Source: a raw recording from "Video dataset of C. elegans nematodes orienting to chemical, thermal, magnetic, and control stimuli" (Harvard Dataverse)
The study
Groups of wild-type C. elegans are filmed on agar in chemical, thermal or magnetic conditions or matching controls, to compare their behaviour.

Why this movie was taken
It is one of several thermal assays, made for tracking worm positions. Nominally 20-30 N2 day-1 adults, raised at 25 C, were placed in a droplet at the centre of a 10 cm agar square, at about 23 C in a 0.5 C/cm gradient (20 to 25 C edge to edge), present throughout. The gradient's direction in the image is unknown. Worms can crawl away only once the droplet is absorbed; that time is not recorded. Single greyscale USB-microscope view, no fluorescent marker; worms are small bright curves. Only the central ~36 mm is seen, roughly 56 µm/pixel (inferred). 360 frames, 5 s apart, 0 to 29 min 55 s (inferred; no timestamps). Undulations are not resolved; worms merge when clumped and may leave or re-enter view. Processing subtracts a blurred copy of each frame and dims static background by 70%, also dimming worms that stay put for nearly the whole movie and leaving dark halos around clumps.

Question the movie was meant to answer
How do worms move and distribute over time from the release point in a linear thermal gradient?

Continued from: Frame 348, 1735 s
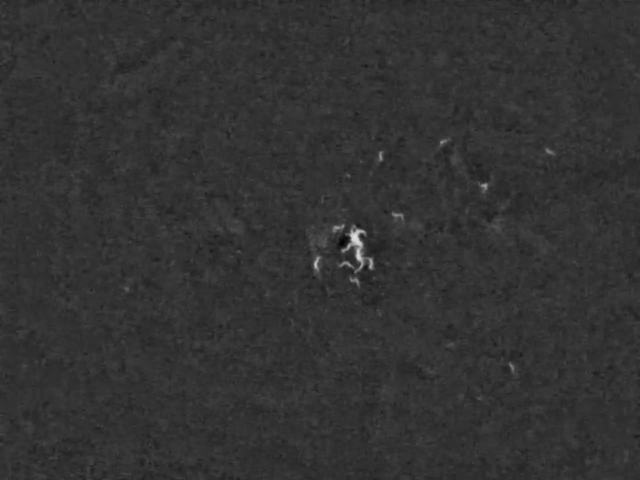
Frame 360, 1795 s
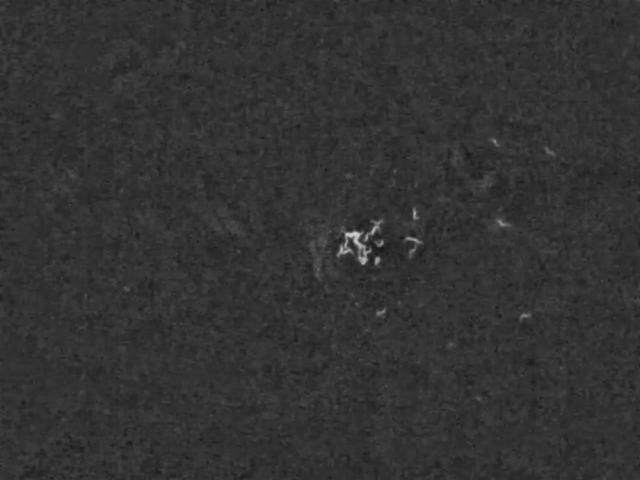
By the end of the recording, the worms have a partly dispersed distribution: a few searchers far out and most animals still near the release point. The worm that had uncurled crawls out to about 13 mm at roughly 0.19 mm/s and pauses for about 20 s. It then runs sideways and inward to about 10 mm. The straight runner turns in place near 8 mm until about 1765 s, then runs on to nearly 10 mm. Its companion comes in from about 5 to below 4 mm, while another backtracks and crosses near 8 mm. Each path fits runs broken by reorientations, without a shared heading.

The arcing worm rejoins the aggregate by about 1755 s. The aggregate then splays into a loose network, so contacts still retain worms even as packing relaxes. Two worms meet and touch 3 mm out, and another reaches about 4 mm on a different side.

The farthest four, including the inactive worm at 12 mm, all lie on one side. That fits a positional bias, but repeated one-sided exits could produce it. Without the gradient direction or a control, thermotaxis remains unproven.

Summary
*C. elegans* crawls by dorsoventral bending and searches by runs broken with reversals and sharp turns, which thermosensory neurons such as AFD can bias. Here, release from the group limited that search. The worms began as a loose patch (0 s), overlapped in a clump by 30 s and packed into a solid block by 130 s, probably drawn together by a shrinking water film. The aggregate then repeatedly opened and regathered. The first sustained departure came at 485–530 s, when one worm ran to about 9.5 mm at roughly 0.25 mm/s and then turned back; a second distant worm was present by 790 s and had returned by about 895 s. From about 820 to 1400 s worms often left, but most outings ended within 3–4 mm, probably in rejoining. The aggregate broke open at 1475 s, and by 1500–1545 s several worms were making longer runs broken by turns or pauses, some later reaching 10–13 mm. At 1795 s four worms lay roughly 8.5–12 mm out, while most remained in or near a loose network at the release point.

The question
The movie answers this partly. It shows how the worms moved and spread: they clumped (130 s), cycled between leaving and rejoining (790–1400 s), then dispersed partially through run-and-turn search (1475–1795 s). The final distribution is one-sided, with the four farthest worms all on the same side (1795 s). It does not show whether temperature caused this. Headings diverged, with two long runs about 120–130° apart (1615–1635 s), few animals travelled, and exits were repeatedly one-sided. The worms stayed within about 0.7 °C of the starting temperature. In two no-stimulus recordings from the same collection the worms also stay clumped and leave over many minutes, and in one of them the distant worms are also mostly on one side late in the recording (1650 s), so neither feature requires a gradient. The unknown gradient direction and the unrecorded time of droplet absorption leave thermotaxis untested.

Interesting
First, freed worms repeatedly return to the aggregate (360–390 s and 890–1400 s), although N2 is largely solitary. Residual moisture, contact or local search could explain this; the similar clumps without a thermal gradient argue against a thermal cause. I am confident of the cycling, but not of its cause or of every individual identity. Releasing worms singly, blotting the droplet, or comparing npr-1 mutants with N2 would separate these.

Second, one worm travels about 12–13 mm by 905 s, then hardly moves from about 950 s to the end, with only slight posture changes. It could be quiescent, injured or stuck. I am confident of the inactivity, not of the cause. Higher magnification, to score pumping and the response to touch, would help.

Third, long-range exits favour one side. A faint arc on the opposite side (1230–1795 s) might mark a drying margin, but could be an imaging artefact. Thermal bias, uneven drying, following of tracks or chance could produce the asymmetry; my confidence in any one is low. Rotating or removing the gradient while imaging the liquid edge would test this.

